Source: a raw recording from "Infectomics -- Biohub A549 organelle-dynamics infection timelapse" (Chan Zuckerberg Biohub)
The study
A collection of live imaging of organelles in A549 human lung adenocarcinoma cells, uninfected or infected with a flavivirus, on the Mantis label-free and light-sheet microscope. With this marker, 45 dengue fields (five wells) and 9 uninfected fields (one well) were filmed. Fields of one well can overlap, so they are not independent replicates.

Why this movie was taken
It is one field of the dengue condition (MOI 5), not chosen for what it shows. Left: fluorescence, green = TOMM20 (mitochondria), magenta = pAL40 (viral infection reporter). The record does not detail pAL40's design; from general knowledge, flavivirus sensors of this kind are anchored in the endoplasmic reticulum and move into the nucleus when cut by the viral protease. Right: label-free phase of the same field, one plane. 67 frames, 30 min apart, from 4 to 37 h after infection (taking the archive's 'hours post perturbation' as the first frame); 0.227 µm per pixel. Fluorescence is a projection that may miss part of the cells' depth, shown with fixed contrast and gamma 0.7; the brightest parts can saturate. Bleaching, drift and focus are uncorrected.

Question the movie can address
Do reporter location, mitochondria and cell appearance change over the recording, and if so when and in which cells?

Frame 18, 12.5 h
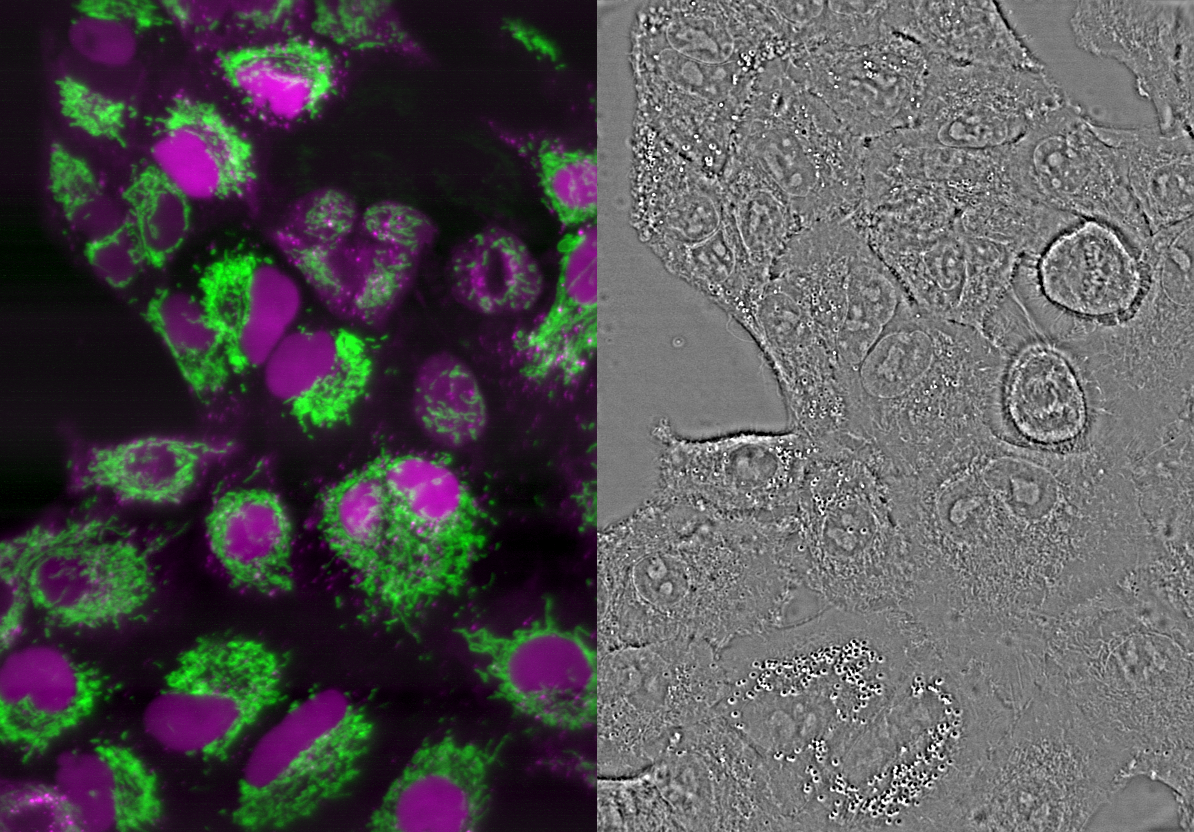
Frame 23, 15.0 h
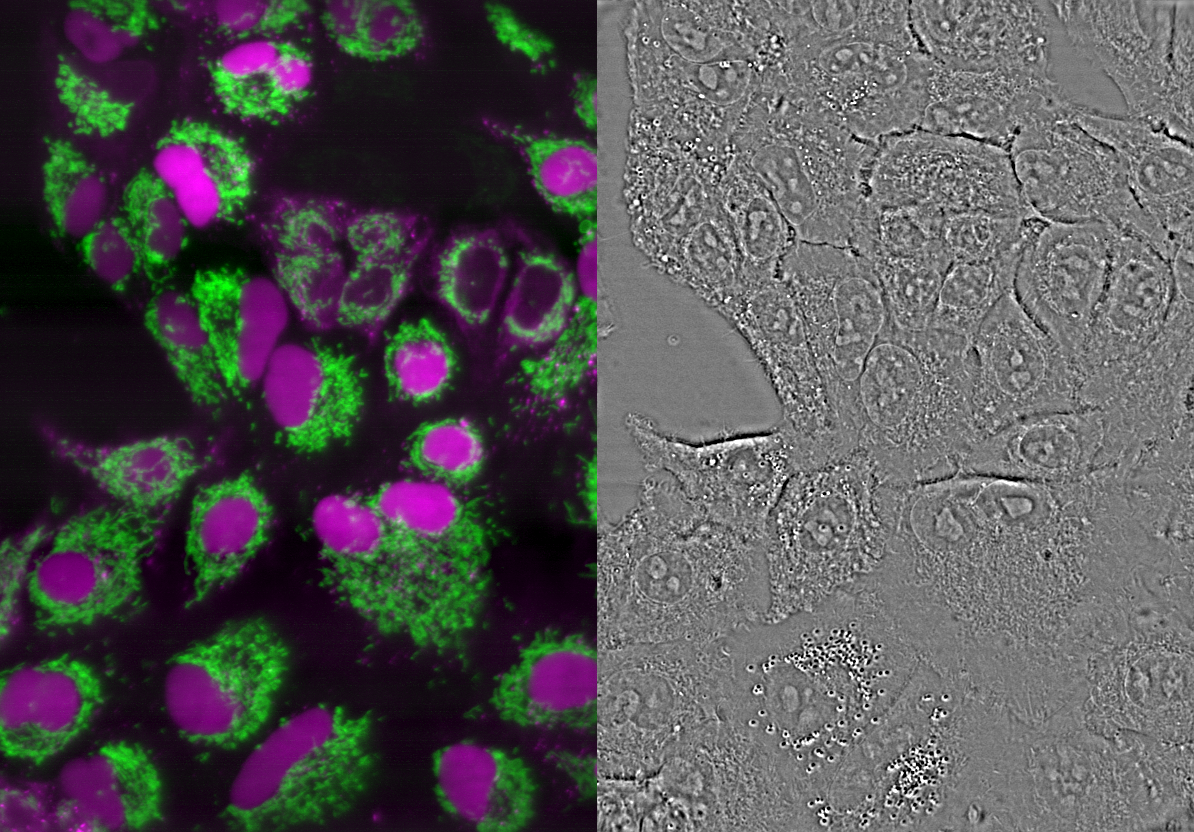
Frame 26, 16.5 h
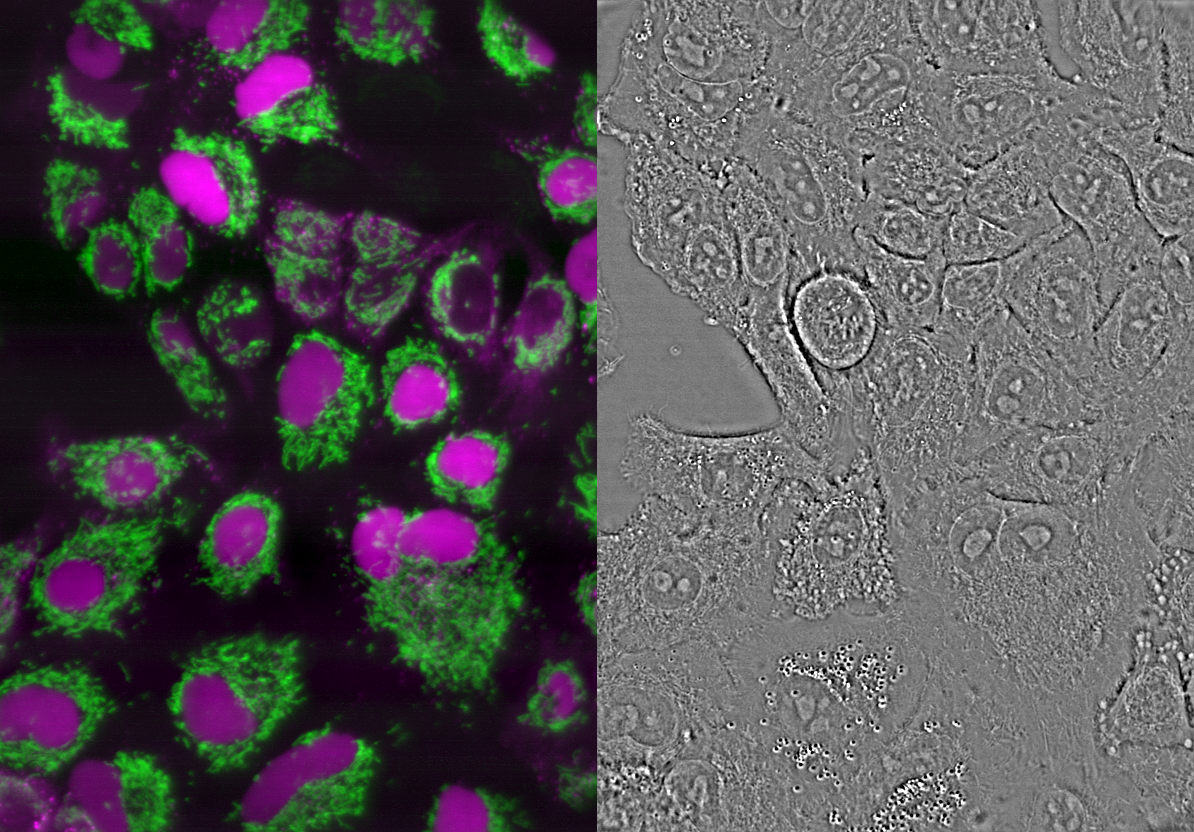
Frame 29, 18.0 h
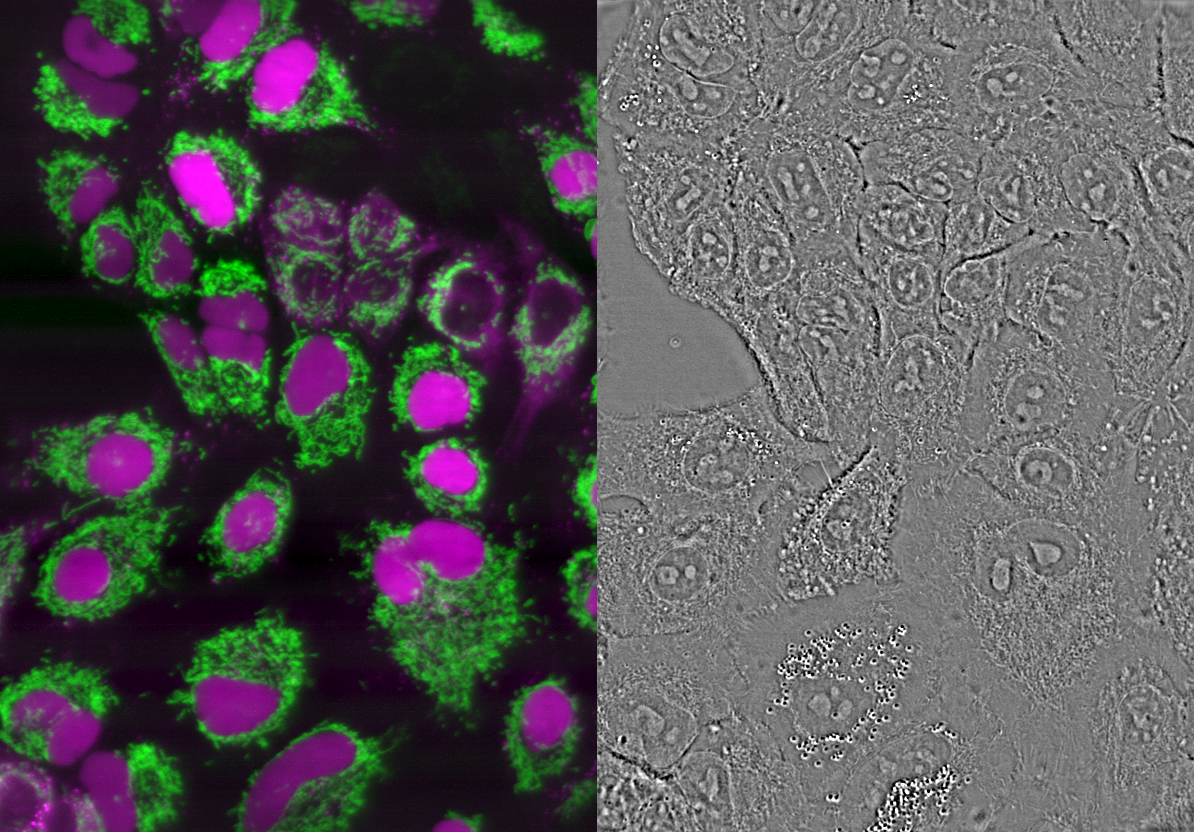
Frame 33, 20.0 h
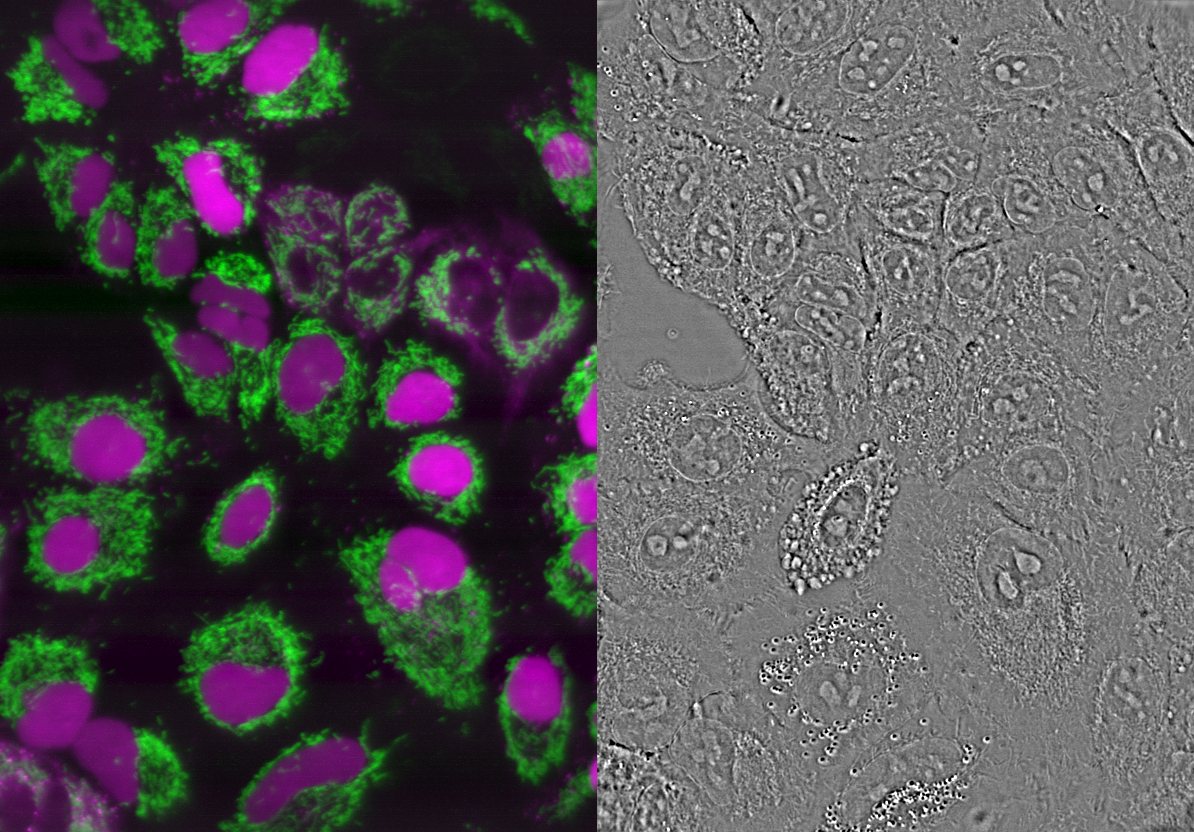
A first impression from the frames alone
A contiguous patch of pAL40-expressing cells never activates, and none of its followed members dies. These cells carry plenty of cytoplasmic pAL40 and divide between about 10.5 and 13 h, yet visible members keep dark nuclei to 37 h while neighbours touching them fill. Sisters agree with each other. All nine followed deaths with reporter are in activated cells, and none is seen in this group. The cells are few and related, so a shared escape from infection, a shared antiviral state or a poorly cleavable reporter would all fit. At MOI 5, and with producing neighbours for a day, simple chance escape becomes less comfortable if virus is effectively reaching every cell.

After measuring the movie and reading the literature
Some related cells never show the infection signal
In one dengue-treated field, 8 of 33 counted cells still kept the infection sensor out of their nuclei at 37 hours, six of them side by side among lit neighbours; they come from about four starting cells, so simple escape from the first dose explains them at least as well as shared protection.

What is untested comes first. These movies contain no stain for virus or interferon, so whether the dark cells are uninfected, resistant or carry a poor reporter cannot be decided here, and the one founder-level test of clustering came out null.

What is seen is clear. At 37 h, 8 of 33 counted cells in this field have dark nuclei (3.8-11.5, against at least 15.6 in 25 activated cells). Six lie together and descend from a punctate pair and a neighbour that divide at about 10.5-13 h; two form a separate corner pair. A cell beside the patch divides at the same time and fills, from 21.5-31.3 to 63.5-73.5. The uninfected field opened stays dark. The dark cells are not perfectly flat: A1, A2 and the corner nucleus match or exceed their surroundings earlier in the movie, and C and B1 readings rise a little late, though placement and overlying signal affect them.

The description needs narrowing. There is no single patch. Counting cells, dark neighbours exceed chance, but that counts daughters. Counting founders, about 4 of 25 are dark and not detectably clustered (p=0.47; 0.64 with probable sisters merged), with little power and hand-assigned fates. Dark cells recur in 3 of 4 other dengue wells, but none of the three counted is significantly clustered by itself. By eye, single dark cells divide into two dark daughters in A3, B2 and A4. Groups in B2 and A4 lag and then mostly activate, which is delay rather than refractoriness. Survival is not a rule: no death was seen among the 8, where about two might be expected, but one dark cell dies in A4 at frame 31.

Escape from the inoculum is the simplest reading, at about 50%: 3-4 dark founders correspond to an effective multiplicity near 2. That A549 receive less than the nominal 5, and that daughters agree because progeny virus needs another cycle, are inferences. Against it, the daughters spent about 24 h beside activated cells, and activation continues late in places. A shared less permissive state is the main rival (30%), then slow infection (10%).

The nearest paper opened, PMC9640912, times a similar sensor in U2OS (from about 8 h, half-maximum about 14 h) and, in the passages read, does not treat unactivated sisters. The projection can blur single readings but not easily a several-fold contrast between neighbours. What is left as new is descriptive: dark sister groups to 37 h. NS3, dsRNA and IFIT1 staining of tracked lineages, with founders as the unit and fields grouped by well, would decide.

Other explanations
Shared or inherited lower permissiveness: about 30%. FOR: adjacent, probably related cells; in B2 a contiguous group with thin filamentous mitochondria at frame 1 lags its surroundings; an A4 group also lags. AGAINST: most of those cells do activate and in B2 one member stays dark, so members disagree and this is mainly delay; 2 groups only, kinship and mitochondrial shape judged by eye, not measured; founder test null.
Slow or weak infection that would fill after 37 h: about 10%. FOR: late activators in A4; some late rises in C1, C2 and B1. AGAINST: the rises are small, C1 falls back, C2 depends on placement, and none reaches activated levels.
Local interferon protection: about 5%. FOR: known in A549 for other viruses (PMC9682998, abstract only). AGAINST: directly adjacent cells activate; no interferon readout.
Poorly cleavable or importing reporter: about 5%. FOR: not excluded without NS3 stain. AGAINST: dark cells in several wells would need separate defects or a common subclone; lagging groups do fill later.
Imaging artefact as the whole cause: under 1%; bright nuclei lie beside dark ones in the same frames.

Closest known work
Nearest opened: PMC9640912 (passages read). FlavER, an ER-anchored NS2B3-cleaved reporter, DENV at MOI 10 in U2OS, 20 h time-lapse; translocation from about 8 h, half-maximum about 14 h. Same: reporter principle and timing. Differs: cell line, duration; passages read do not analyse unactivated cells, sisters or deaths. Left as new: only the description of dark sister groups to 37 h in A549; no mechanism.
Not opened, abstracts only: PMC9682998 (RSV-infected A549 cultures protect bystanders from influenza by interferon; differs in virus, no lineages). PMC6798124 (single-cell influenza and interferon heterogeneity in respiratory epithelium; differs in virus, no lineages). PMC13307960 (heritable innate-immune states in clonal macrophages; no dengue). PMC6039982 (A549 pedigree-correlated toxin response; no virus). PMC12336820 (determinants of orthoflavivirus protease reporter cleavage).
No report of kin-linked dengue escape in A549 was found in these searches.

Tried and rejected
Clustering at frame 67 as evidence of shared resistance: 14 of 23 dark cells over four fields have a dark nearest neighbour (3.9 expected, p=0.0004), but the effect is driven by the main field, 0 of 3 others is significant alone, and daughters are not independent; founder level null.
Survival of unactivated cells as a rule: contradicted by one A4 death.
Division blocking activation: rejected by cell D.
Low reporter as the cause in the upper patch: not supported, perinuclear signal is 22-33 at frame 1.
Absolute nuclear threshold: fails for two A3 cells (19.8, 22.7), dark only relative to their cytoplasm by eye.
Projection and excerpting: the projection stacks ER, puncta and mitochondria over nuclei, so it can raise or blur individual readings and hide a faint nuclear signal; it cannot easily make neighbouring nuclei differ several-fold. 8-bit gamma was inverted; the projection type is not stated. No red saturation at frames 34 and 67, 0.27% at frame 1. Bleaching lowers late values in all cells. Field edges cut the corner pair, and stopping at 37 h creates the word 'never'.
Limits: scoring by eye, one reader, not blind. The filled-nucleus count is crude, with a dropout at the empty B3 frame 37. Hand-placed points missed cell D at frames 46-52 and the A4 neighbour at frame 30; these were not used.

